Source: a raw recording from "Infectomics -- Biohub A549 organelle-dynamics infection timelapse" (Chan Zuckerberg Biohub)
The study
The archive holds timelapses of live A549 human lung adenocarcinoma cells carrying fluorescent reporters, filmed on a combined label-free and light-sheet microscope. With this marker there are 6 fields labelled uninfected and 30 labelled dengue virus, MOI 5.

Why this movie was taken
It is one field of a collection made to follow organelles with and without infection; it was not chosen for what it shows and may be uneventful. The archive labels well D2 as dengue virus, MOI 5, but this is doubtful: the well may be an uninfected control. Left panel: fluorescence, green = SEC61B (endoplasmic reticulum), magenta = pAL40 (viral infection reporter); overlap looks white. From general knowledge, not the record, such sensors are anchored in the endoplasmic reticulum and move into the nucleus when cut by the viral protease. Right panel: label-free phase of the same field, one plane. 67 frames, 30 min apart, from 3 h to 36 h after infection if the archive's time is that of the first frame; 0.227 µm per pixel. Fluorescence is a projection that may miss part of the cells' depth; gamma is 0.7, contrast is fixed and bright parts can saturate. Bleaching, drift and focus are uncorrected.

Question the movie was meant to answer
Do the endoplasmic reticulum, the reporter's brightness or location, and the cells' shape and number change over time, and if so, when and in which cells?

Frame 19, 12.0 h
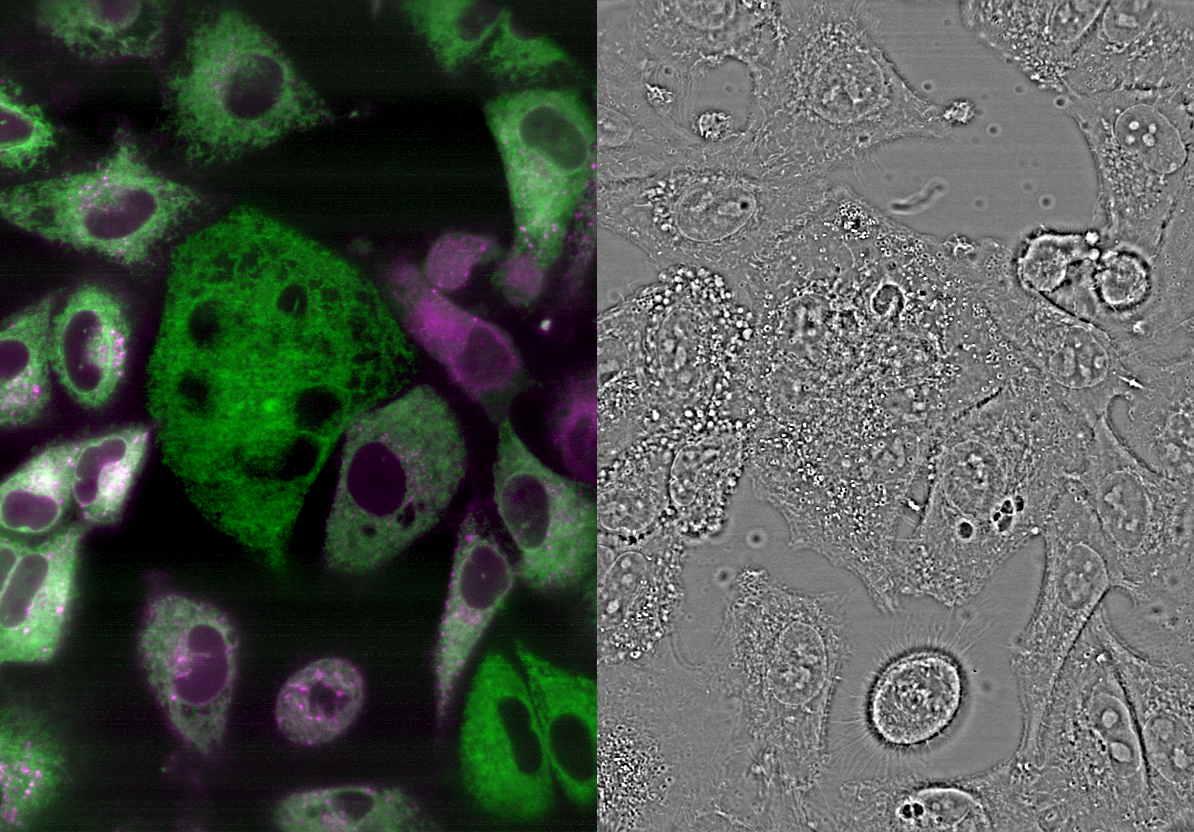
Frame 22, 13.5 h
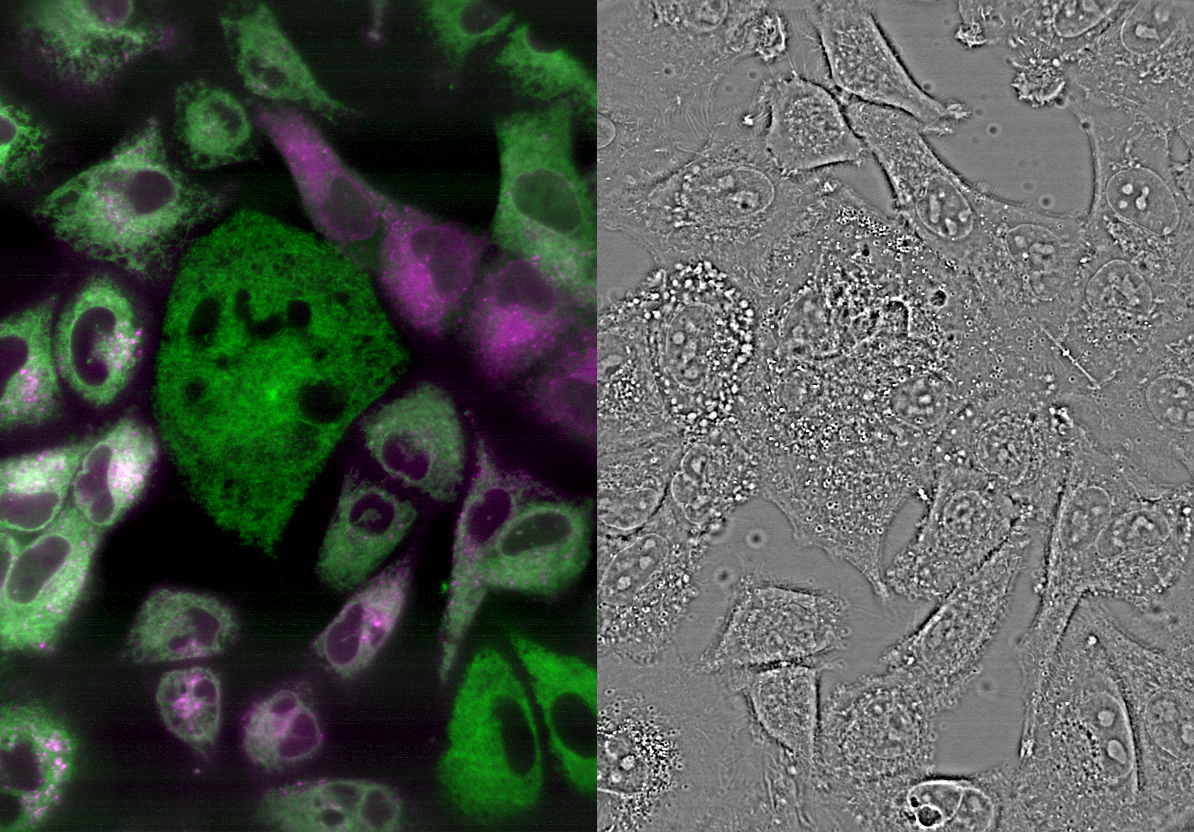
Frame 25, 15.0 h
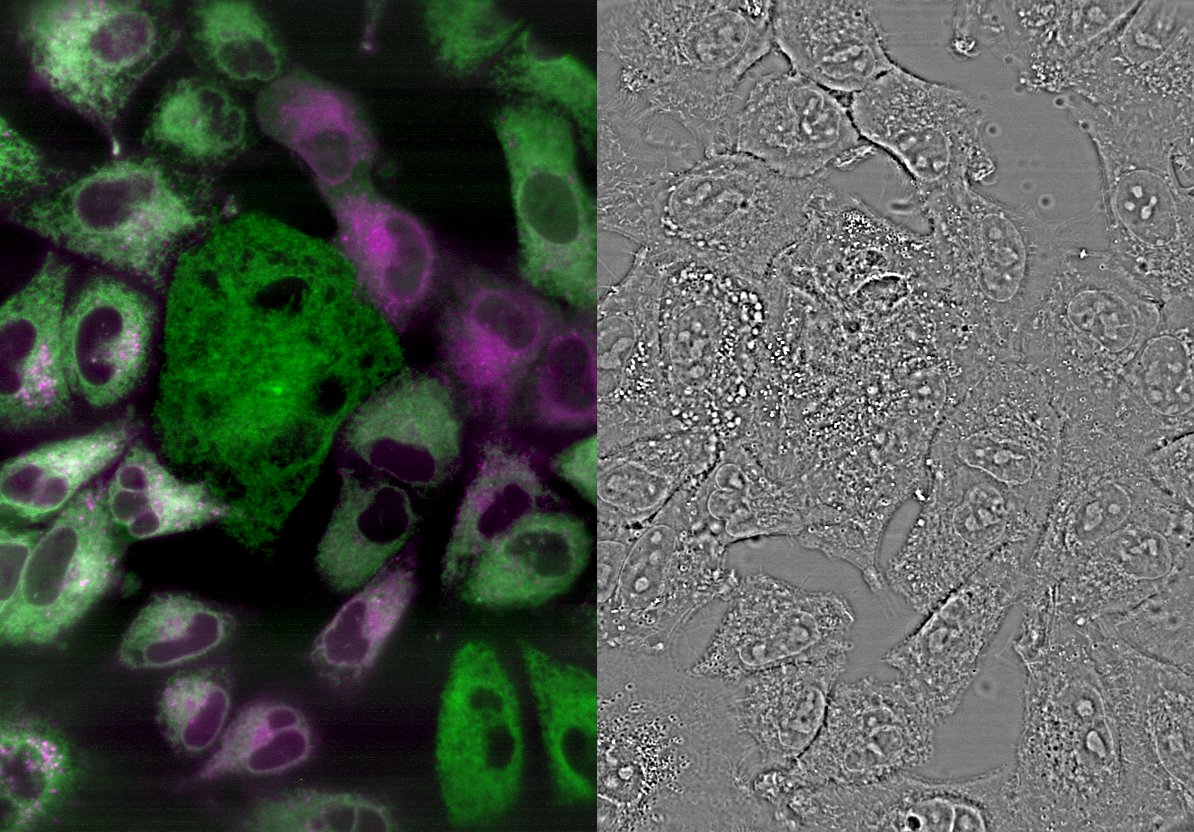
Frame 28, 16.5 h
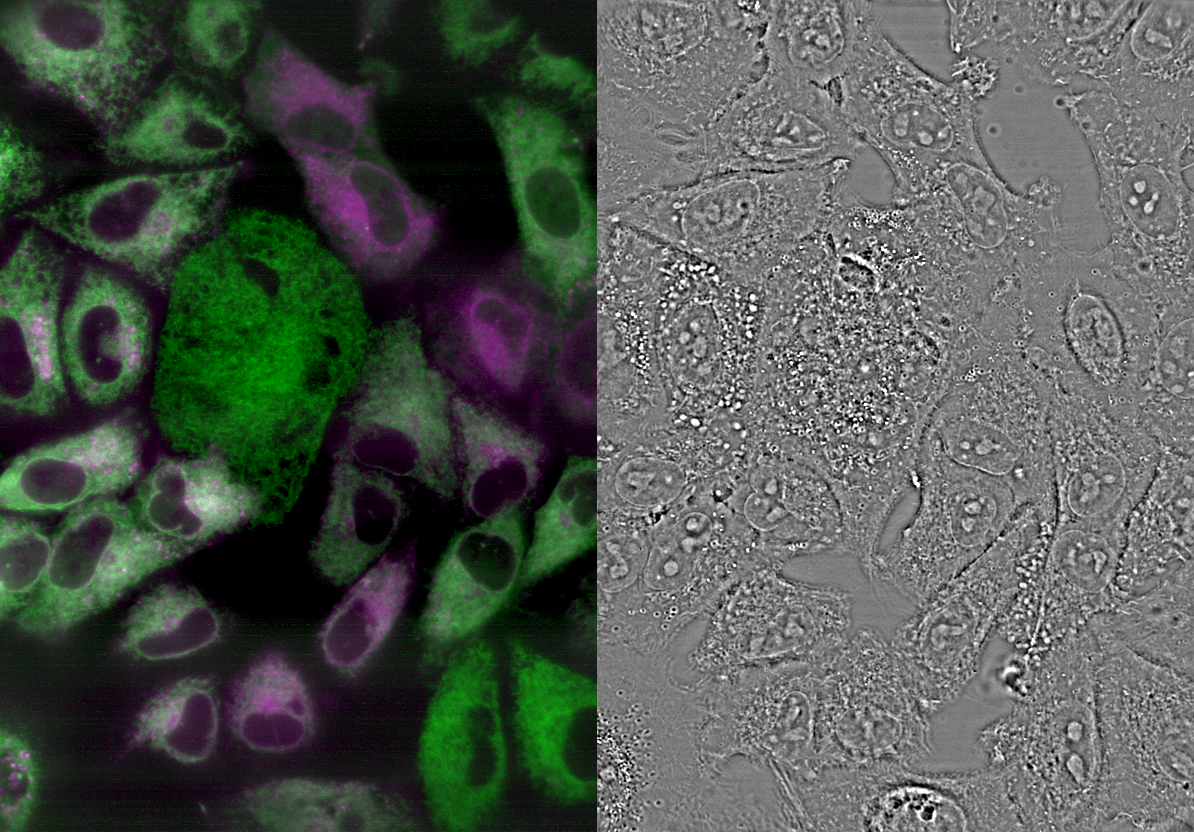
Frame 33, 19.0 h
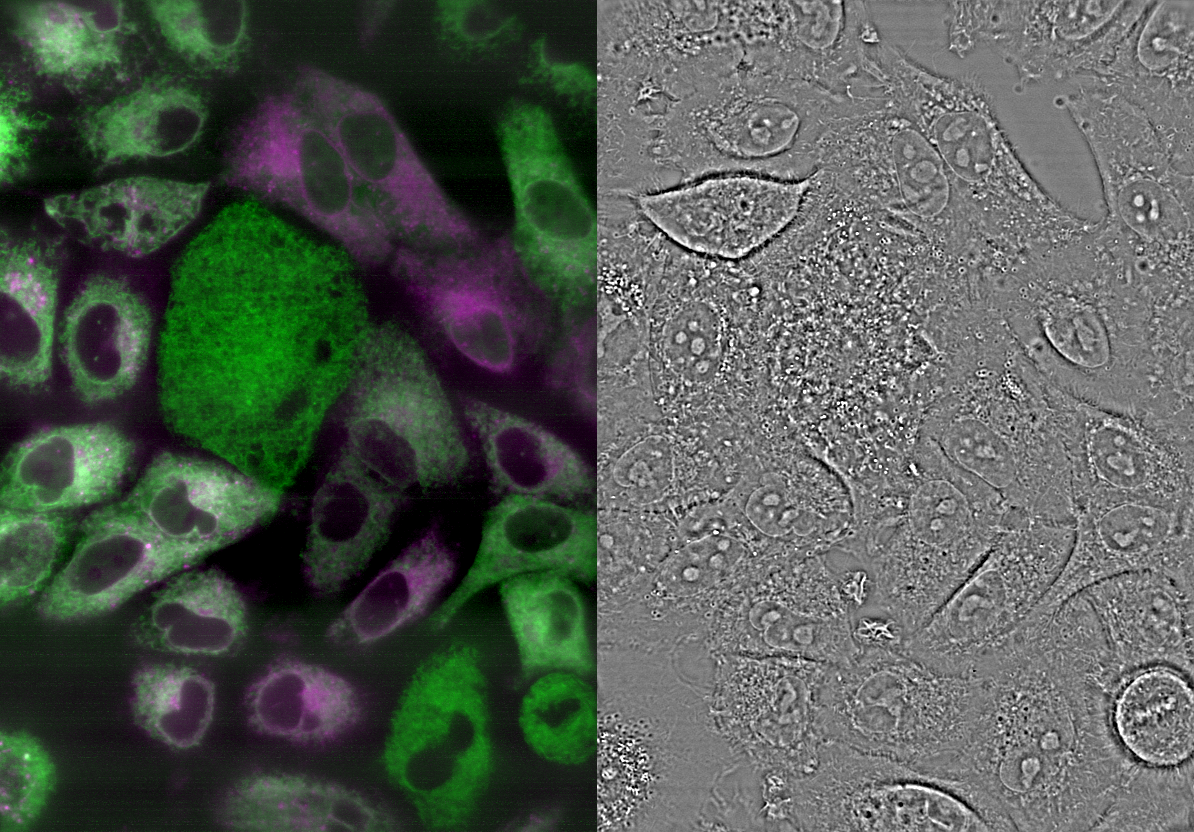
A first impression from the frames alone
Both daughters of one vacuolated mother deteriorate: one dies, its sister shrinks and fills with granules. Seen: the neighbour gains ER-free holes and dark phase bodies at 12.0 h and divides at 13.0-13.5 h. Its daughters have lobed or ring-like nuclei. Following the pair through the sheets, the upper daughter appears to be the cell that contracts by 31.5 h and fragments by 34.5 h. The lower daughter appears to be the small cell that shrinks and becomes granular in phase from about 29-30 h. The notes treat these as two unrelated stressed cells. Inference: damage before or during the mother's mitosis (vacuolation, mis-segregation, envelope defects) was inherited by both. Sisters of other divisions nearby stay healthy or divide again. Known from other work: sister cells often share death fate and timing. The reporter gives no sign of protease in either cell, so this looks like lineage-linked decline rather than infection.

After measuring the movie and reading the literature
Two sister cells decline together; one dies
In one lung cancer cell family, both daughters looked normal for about 13 hours and then shrank and filled with granules, one of them dying before filming ended, with no clear sign from the infection reporter; a single pair cannot show whether shared ancestry was the cause.

The test that would show a lineage effect, sister against neighbour concordance over many deaths, could not be run. In 1 of 3 closely tracked sister pairs both cells declined, and 1 of those 2 died.

The described events are real. The cell at the lower right of the syncytium carries phase-dark bodies by 6.5-7.5 h, earlier than stated, and divides at 12.5-13 h. The two failing cells are its daughters. Their notched, ring-like nuclei become smooth ovals within hours, and both look ordinary for about 13 h.

From about 25 h both shrink and gain bright phase granules, from roughly 4% to 16% of a central disc. The upper contracts at 31.5 h and fragments at 34.5 h, blebbing as in apoptosis (no caspase marker). The lower is shrunken but intact at 36 h.

Several measurements temper this. Neighbour P, the only measured control, rose to 10.4% before falling back, so the sisters separate from it only after about frame 54. The lower sister's granules rise before the upper's. Puncta appear in both at frames 49-51 by eye, but the lower sister scored as many when healthy, so puncta are not a shown precursor of death.

Projection or focus could produce part of it: shrinking cells thicken, which can brighten projected ER spots, and rounding moves cells through the single phase plane and adds edge halo. Neither could produce the lineage, the fragmentation, or the survivor's granules, which persist while it stays attached. Full frames were used, not averages.

Infection is unlikely. In D3 and D4 the reporter fills most nuclei by mid-movie; nothing like it is seen in D2 sheets. The lower sister's nuclear ratio falls near zero. The upper's rises to about 0.65, partly a small real nuclear rise, but never exceeds the cytoplasm.

Damage through a faulty mitosis is not supported. Two of two other tracked divisions gave equally notched nuclei and 4 of 4 daughters lived. Granularity is reversible in several cells, and in one other pair only one sister became granular.

Ancestry and position are confounded because the sisters touch. That 2 of 2 followed close non-sisters stay healthy mildly favours something particular to the pair. A similar pair in C2_0006 is unmeasured and in an unwell well.

The nearest opened paper, PMC6299096, shows correlated sister death times in 93 drug-treated pairs. This is one possible further case without added drug. Tracking many reporter-negative pairs, counting censored cells, with a caspase marker, would decide it.

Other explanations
1. Coincidence of two stressed cells. FOR: granular cells recover or divide: the mother at frames 1-10, left-edge cells at 5-30, one dividing at 58, a lower-left cell granular at 44-54 and smooth by 67; L alive at the end. AGAINST: both sisters also shrink, in overlapping hours. About 32%.
2. Shared local environment (beside the syncytium, debris, light). FOR: the sisters touch; bright debris lies on U's border from frame 34. AGAINST: 2 of 2 followed close non-sisters, P and Q, stay healthy. About 18%.
3. Dengue infection. FOR: archive label; granular and dying cells are common in D3; U's nuclear ratio rises late. AGAINST: in D3 and D4 most nuclei fill with reporter by about frames 15-24; none seen doing so in D2 sheets; L's ratio falls near zero. About 7%.
4. Damage inherited from a faulty mitosis (inside the 40%). FOR: dark bodies before division; notched nuclei after. AGAINST: 2 of 2 other tracked divisions give notched or multi-lobed daughter nuclei, and 4 of 4 of those daughters live, one dividing again at 60; the syncytium carries similar dark bodies and persists. About 10%.
5. Artefact. AGAINST: continuous tracks, small drift, phase and fluorescence agree on shrinkage and fragmentation. About 3%.

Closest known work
NEAREST: PMC6299096 (opened). HCT116 lineages; sister times to death under cisplatin correlate (rho about 0.64, 93 pairs); similar sister fates reported not to arise from proximity. Same: sister fate similarity. Differs: drug, large n, no ER marker.
PMC6303304 (opened): leukaemia cells; sister times to death under vincristine strongly correlated. Differs: drug, non-adherent cells.
PMC4890426 (opened): competing-risks analysis of kin concordance; excluding censored cells biases concordance. L is such a censored cell.
PMC9640912 (not opened): protease-dependent live ER reporter for dengue; not lineage.
LEFT AS NEW: only a description, in one A549 pair without added drug, of SEC61B and phase appearance before one death.

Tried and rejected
Whole-cell watershed: trend only for U and L, leaked for P and Q. Refractile-object detector: swamped by ordinary granules, so no automated death count. Puncta count: rejected as a marker for L because healthy L scored 10-13 at frames 28-36 and P reached 10. Lobed nuclei as a sign of mis-segregation: rejected, 2 of 2 other divisions show them in surviving daughters. Granules as a death marker: rejected, granular cells recover or divide. Concordance statistics: not attempted, too few pairs and deaths.

